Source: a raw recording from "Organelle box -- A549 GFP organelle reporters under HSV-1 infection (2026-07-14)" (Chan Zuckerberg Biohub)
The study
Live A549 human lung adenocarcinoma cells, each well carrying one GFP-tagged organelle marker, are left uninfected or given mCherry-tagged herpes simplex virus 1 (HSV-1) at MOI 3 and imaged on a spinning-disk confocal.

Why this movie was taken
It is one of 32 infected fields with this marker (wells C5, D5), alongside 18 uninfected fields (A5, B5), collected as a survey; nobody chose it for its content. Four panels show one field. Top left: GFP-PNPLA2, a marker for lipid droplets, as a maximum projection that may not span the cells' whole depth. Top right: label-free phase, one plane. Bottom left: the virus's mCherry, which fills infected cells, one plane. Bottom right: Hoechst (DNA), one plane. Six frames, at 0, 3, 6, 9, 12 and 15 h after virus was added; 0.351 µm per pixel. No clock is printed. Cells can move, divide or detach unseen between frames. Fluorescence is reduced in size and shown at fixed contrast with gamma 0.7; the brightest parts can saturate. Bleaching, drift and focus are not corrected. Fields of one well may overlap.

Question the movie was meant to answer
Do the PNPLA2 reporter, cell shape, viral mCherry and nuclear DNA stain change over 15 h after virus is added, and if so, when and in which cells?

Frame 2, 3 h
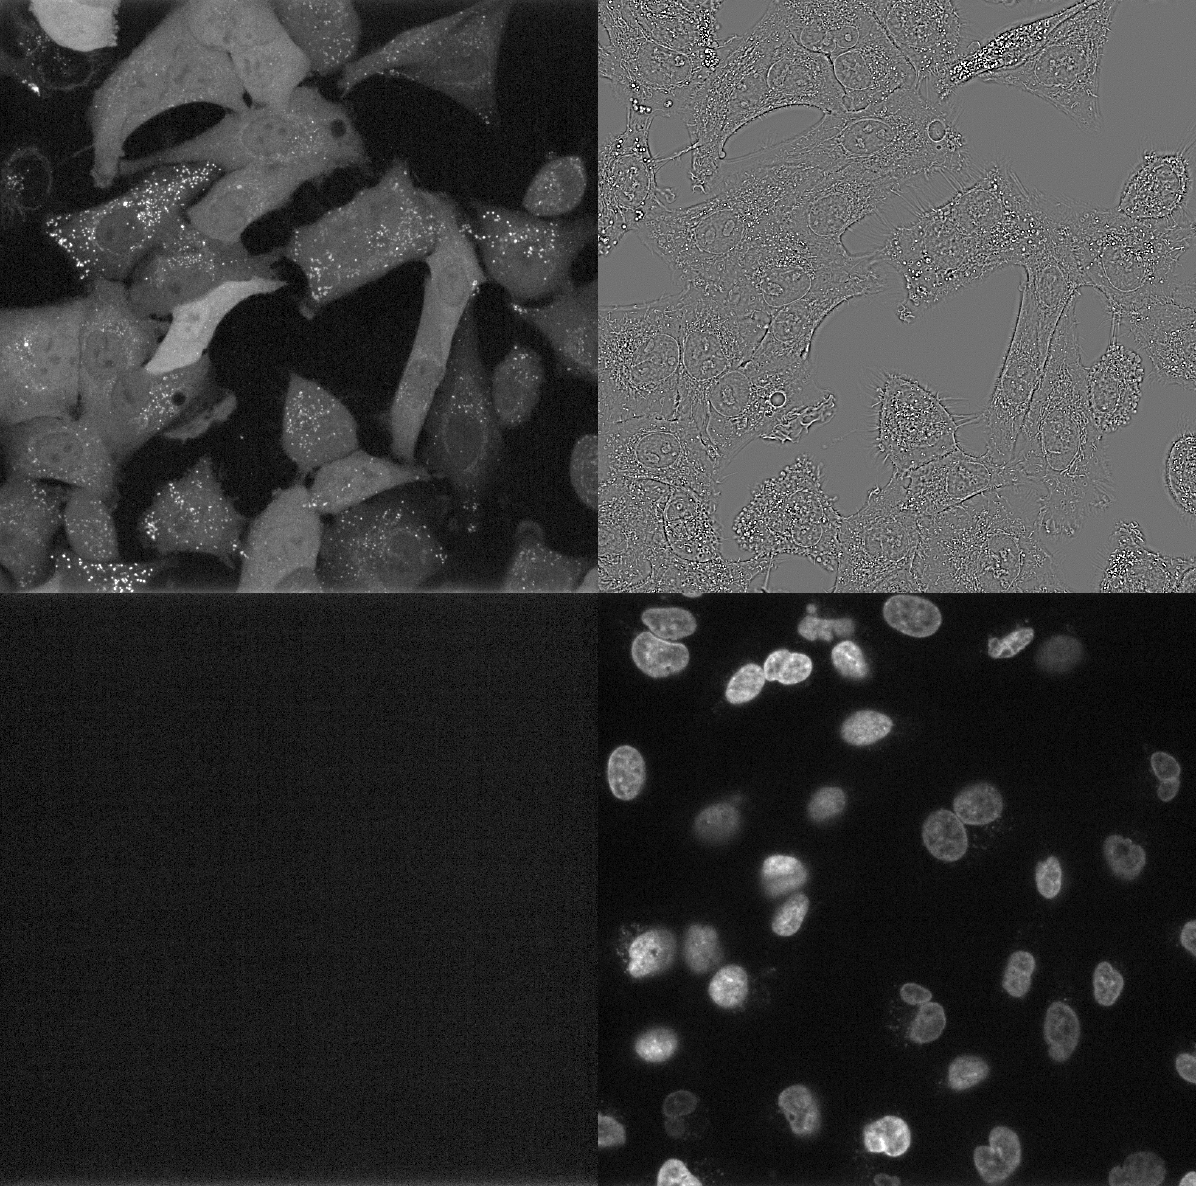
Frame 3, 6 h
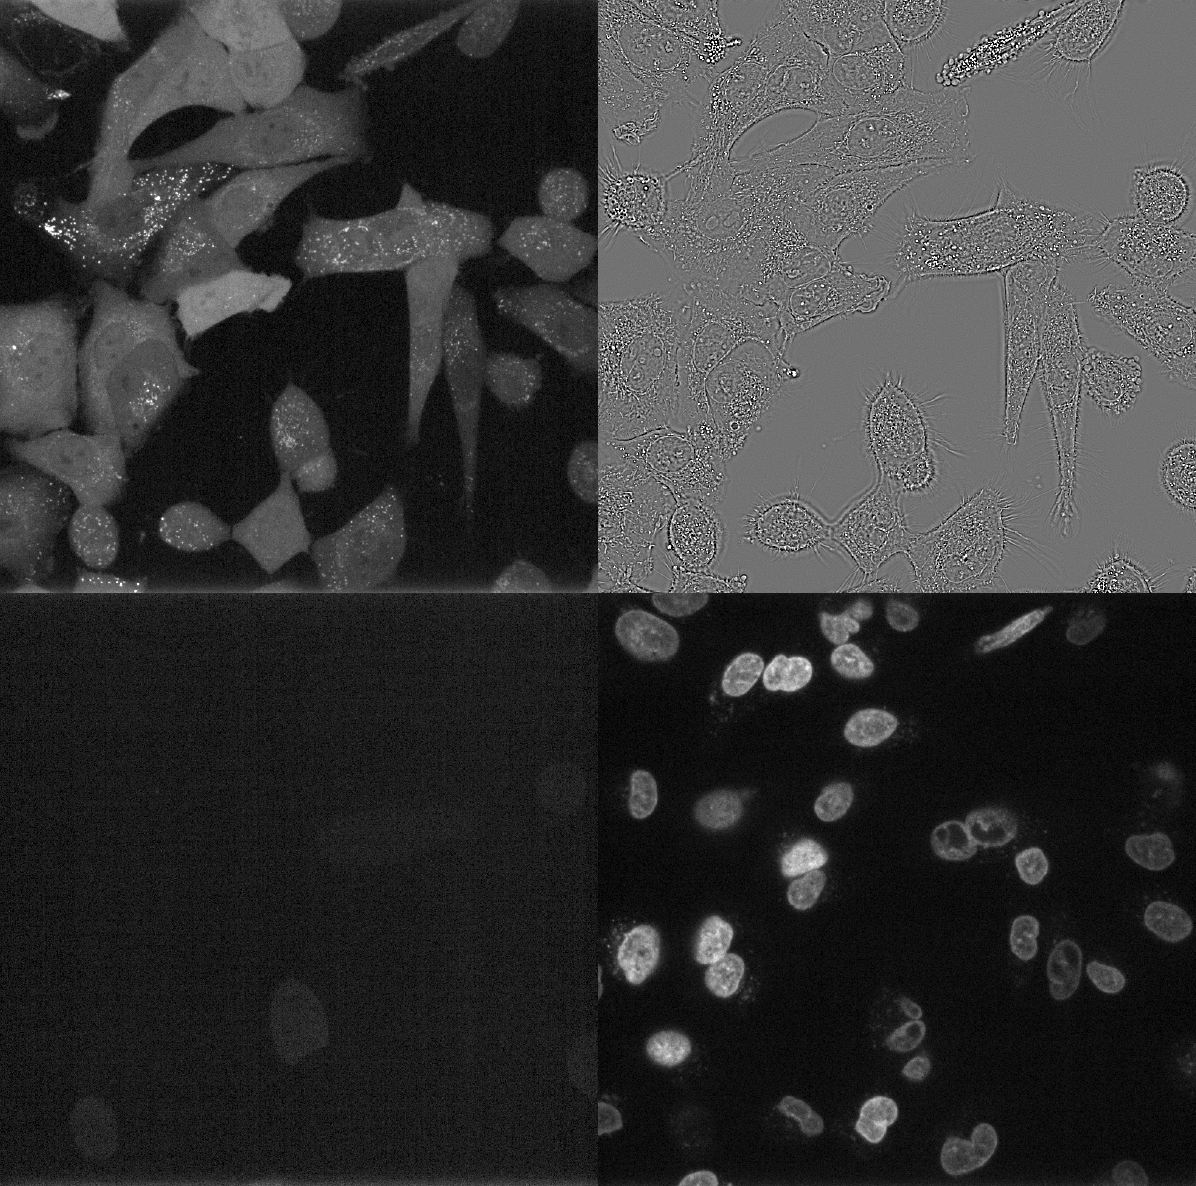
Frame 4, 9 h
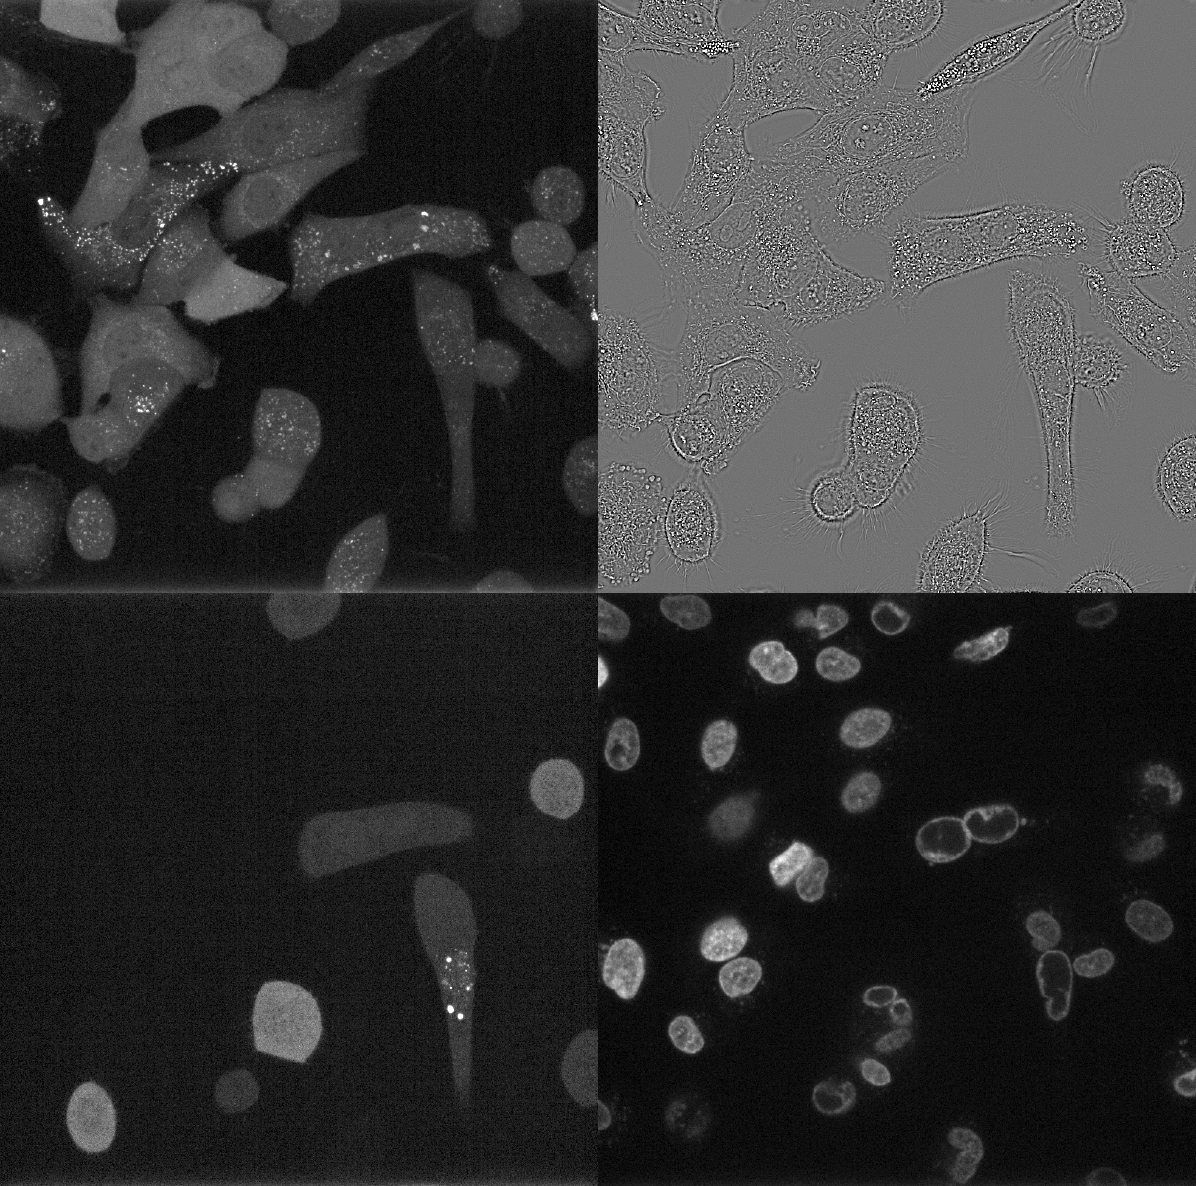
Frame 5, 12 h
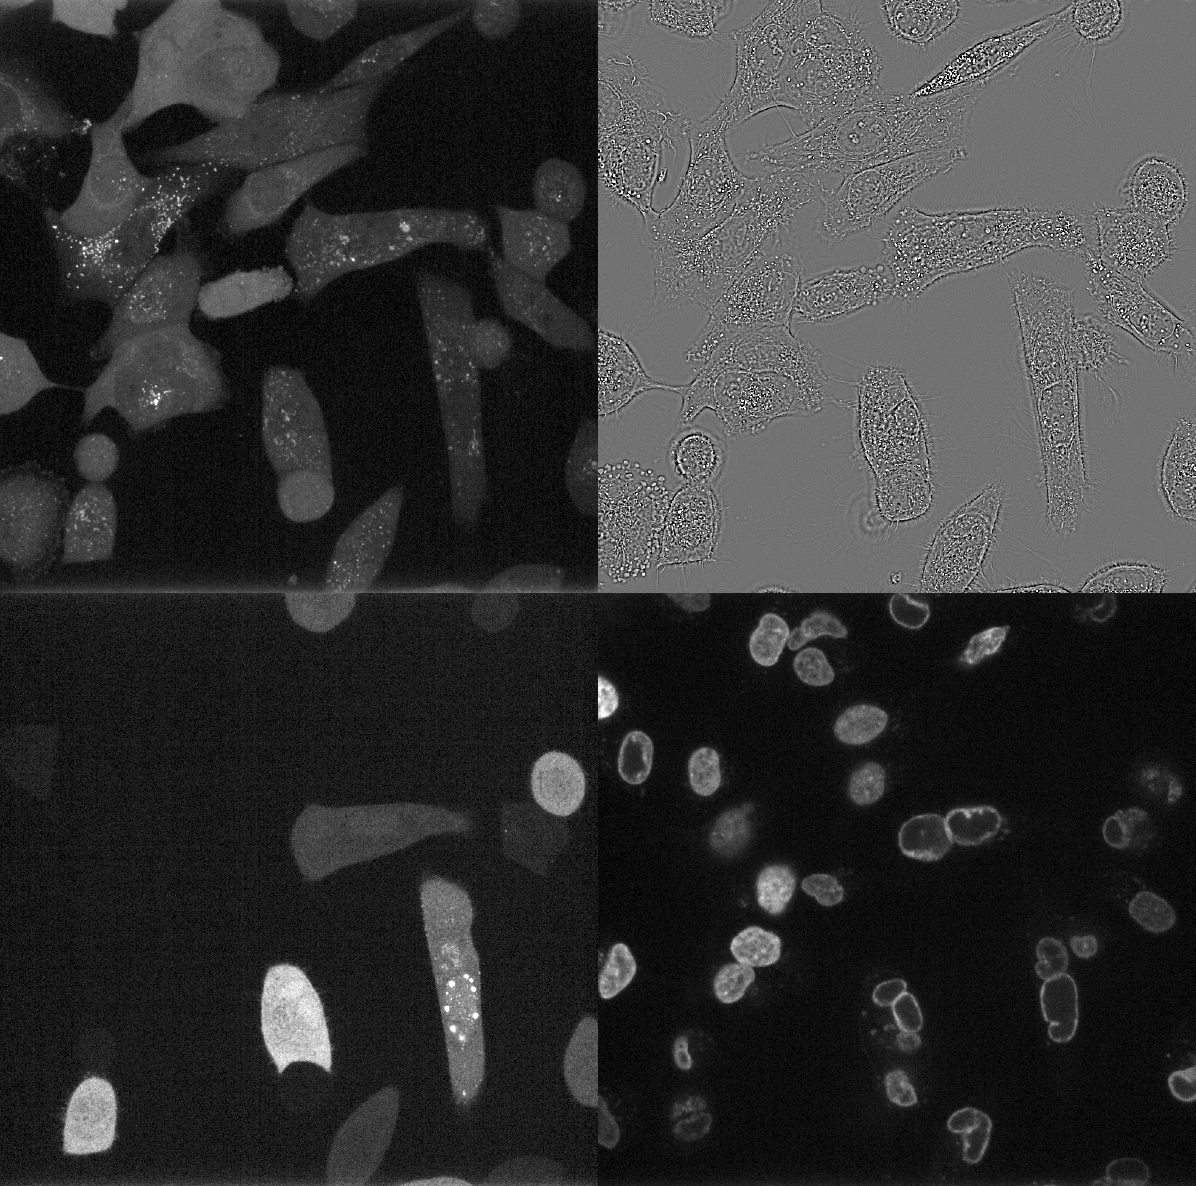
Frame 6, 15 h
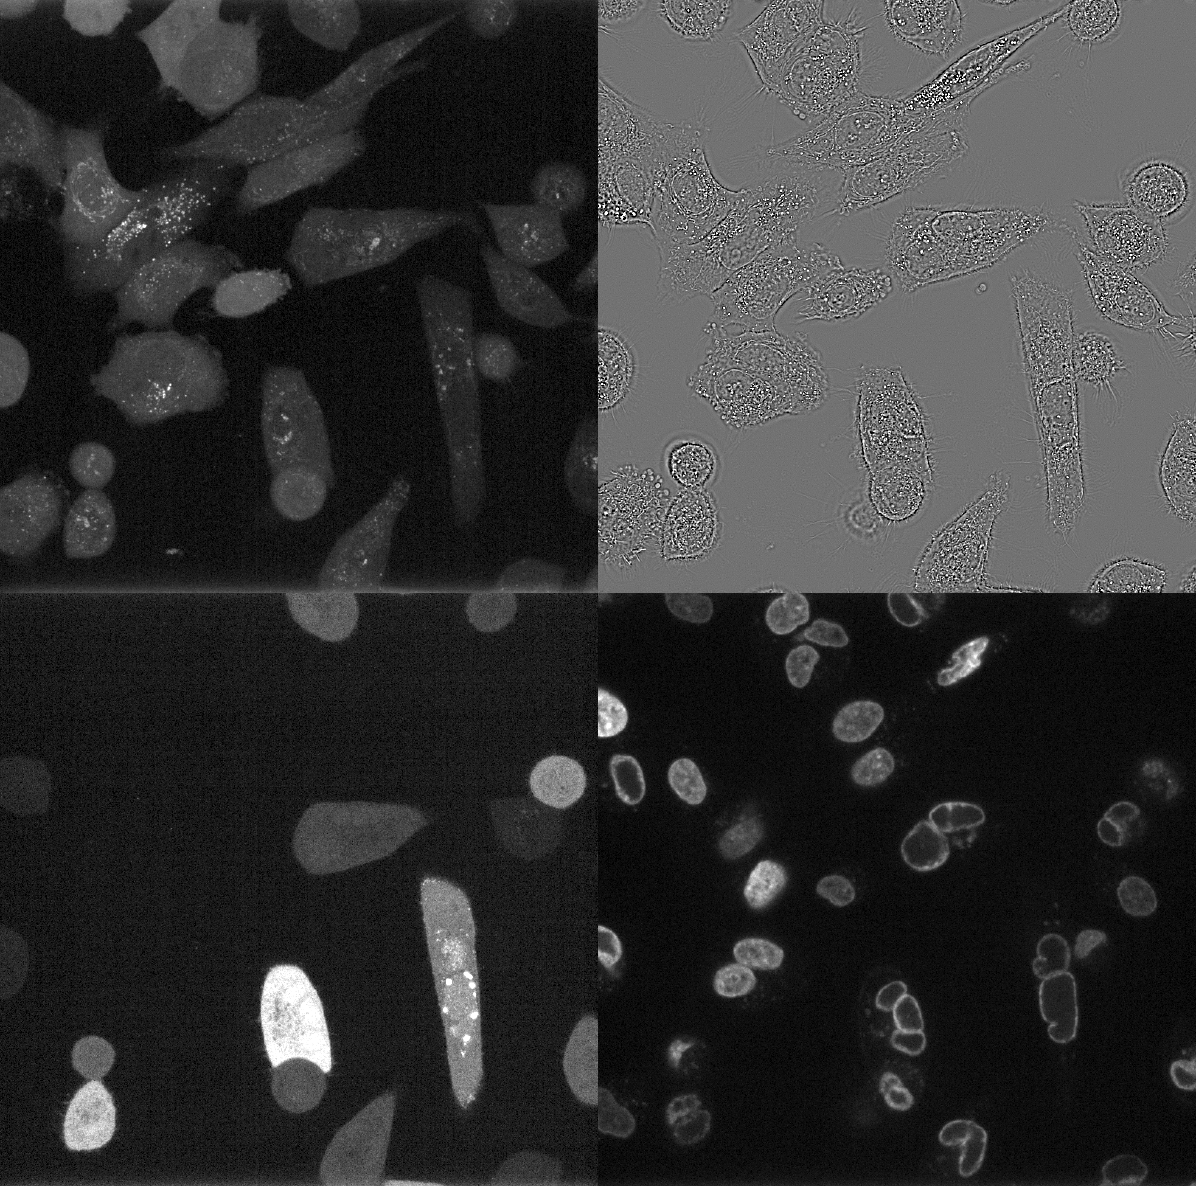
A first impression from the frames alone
Large perinuclear mCherry spots appear as the reporter switches on, in a cell with less diffuse mCherry than a spot-free neighbour. Seen: several bright mCherry spots are present at 9 h, when this cell's diffuse mCherry has only just become visible. By 12-15 h they are larger, more numerous and ring the chromatin-emptied nucleus. The lower-middle cell reaches a higher diffuse level without such spots. Inference: simple concentration-driven aggregation fits poorly, because spot formation does not follow expression level. Delivery of mCherry to lysosomes by autophagy, uptake of mCherry-rich debris, a fusion-related compartment or a cytoplasmic assembly site would fit better. Established: mCherry resists lysosomal degradation and can accumulate there. Per earlier notes, another infected field also has spots in several cells, so this is a minority state and not a unique artefact.

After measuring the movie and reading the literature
Red viral spots sit inside nuclei of some cells
In about a fifth of measured nuclei in herpes-infected cells, the virus's red label forms bright spots, and in 18 of 20 spot-bearing cells most spots lie inside the nuclear outline rather than in the surrounding cytoplasm; what they are made of is untested.

What cannot be tested comes first: no label here identifies the spots, and the record does not say what mCherry is attached to. Their composition is inference.

The spots are real, but the first reader placed them in the wrong compartment. In the elongated cell none are seen at 6 h, about six large ones at 9 h while diffuse mCherry is low, and eight or nine at 12 and 15 h. A spot-free neighbour is two to three times brighter. Growth cannot be judged, because the centres saturate.

Overlays put the spots inside the Hoechst rim, against its inner face. In four infected fields 76 of 85 detections are inside nuclei, against 41.5 expected at random; these come from about 20 cells, 18 of them mostly inside (outlines merged by eye). Two earlier detectors found no enrichment because they flagged cell edges. The replacement rejects edges, which may favour interiors, so the enrichment is an upper estimate. Both panels are single slices, so projection did not create the overlap, but matching z planes are not stated. Nothing was found in 14 uninfected frames.

Spots occupy 8 of 52, 15 of 70 and 15 of 71 nuclei at 9, 12 and 15 h. Spotted nuclei have more cleared chromatin at 9 and 12 h (p = 0.005, 0.034), not significantly at 15 h (p = 0.14). Their cells are not detectably brighter or dimmer (p = 0.40, 0.34, 0.29). That supports the narrow claim that spots do not simply follow total mCherry, without excluding a modest dependence. An earlier negative correlation at 15 h was not reproduced.

Lysosomes, debris and cytoplasmic assembly sites are thus poor explanations for most spots, though a few lie outside nuclei. Clusters of a tagged viral protein fit best: VP26 fusions give grainy and aggregated nuclei in part of the population (PMC3432071). Against this, mCherry fills the cell, most nuclei lack spots, and fine cytoplasmic dots are no commoner in spot-bearing cells. Chaperone-rich VICE domains are a close rival (PMC2752995; PMC12204162).

In the main cell only the cleared one of two nuclei carries spots at 9 h. This is one outline; a two-nucleus cell in another field has spots in both, so I draw no rule from it.

What is left as new is the setting: live A549 cells and a label that also fills the cell.

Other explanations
1. Chaperone-rich VICE domains holding mCherry or a misfolded fusion, about 30%. For: nuclear, beside replication compartments, take up a model misfolded GFP protein (PMC2752995); nascent-protein puncta stud compartment edges (PMC12204162); does not require cytoplasmic particles. Against: reported at 2-3 h at MOI 10, and mCherry is not a known client. No Hsc70 label here.
2. Lysosomal or autophagic mCherry, debris, fusion compartment or cytoplasmic assembly site (first reader's choices), about 8% for the main population. Against: 76 of 85 detections, 18 of 20 cells, nuclear. For: 9 detections lie outside, a few of them real, so a minor cytoplasmic class is possible.
3. Aggregation driven by total mCherry level, about 7%. Against: cytoplasmic level does not differ between spotted and unspotted nuclei (129 v 92, 151 v 203, 165 v 229 at 9, 12, 15 h; p = 0.40, 0.34, 0.29). The small samples do not exclude a modest dependence, and at 9 h the direction is towards more mCherry with spots. Local nuclear concentration is untested.
4. Optical or sampling artefact: hot pixels, bleed-through, autofluorescence, under 3% (absent in uninfected fields; GFP at spots at the 56th percentile of the cell). Spots over or under the nucleus, about 7%: mCherry and Hoechst are single slices and not projections, but equal z planes are not stated and a thick slice could mix depths.

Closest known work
PMC3432071 (opened, passages read), the nearest: HSV-1 with fluorescent VP26. Same: grainy then aggregated nuclear fluorescence in part of the population, dependent on tag, cell type and time (25% of nuclei at 6 h and 70% at 10 h for one GFP virus). Differs: known fusion, mainly nuclear signal, fixed cells, no A549. Left as new: only the setting (live A549, a label that also fills the cell).
PMC2752995 (opened, passages read): VICE domains capture a model misfolded GFP protein beside replication compartments. Differs: fixed Vero cells, early.
PMC12204162 (opened, passages read): VICE condensates and nascent-protein puncta at compartment edges. Differs: no mCherry reporter.
PMC2200795 (search result only, not opened): Hsc70 foci at the periphery of viral transcription sites.

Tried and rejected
Two earlier spot detectors gave no nuclear enrichment (90 of 216 inside, 101 expected). Overlays showed many hits on bare cell edges and corners; a ring-based detector that rejects edges replaced them. The choice was made after seeing the result, though on visible false hits; the new detector also misses true spots with close neighbours. Its edge rejection could favour cell interiors, and the null does not apply that rejection, so the enrichment size is an upper estimate; the overlays in checks do not depend on it. The negative correlation at 15 h from a check (rho -0.32) was not reproduced per nucleus (p = 0.29). Fixed-threshold integration in a check was dropped because it includes the diffuse pool at 12-15 h. Cell-edge dots as support were dropped after a check.

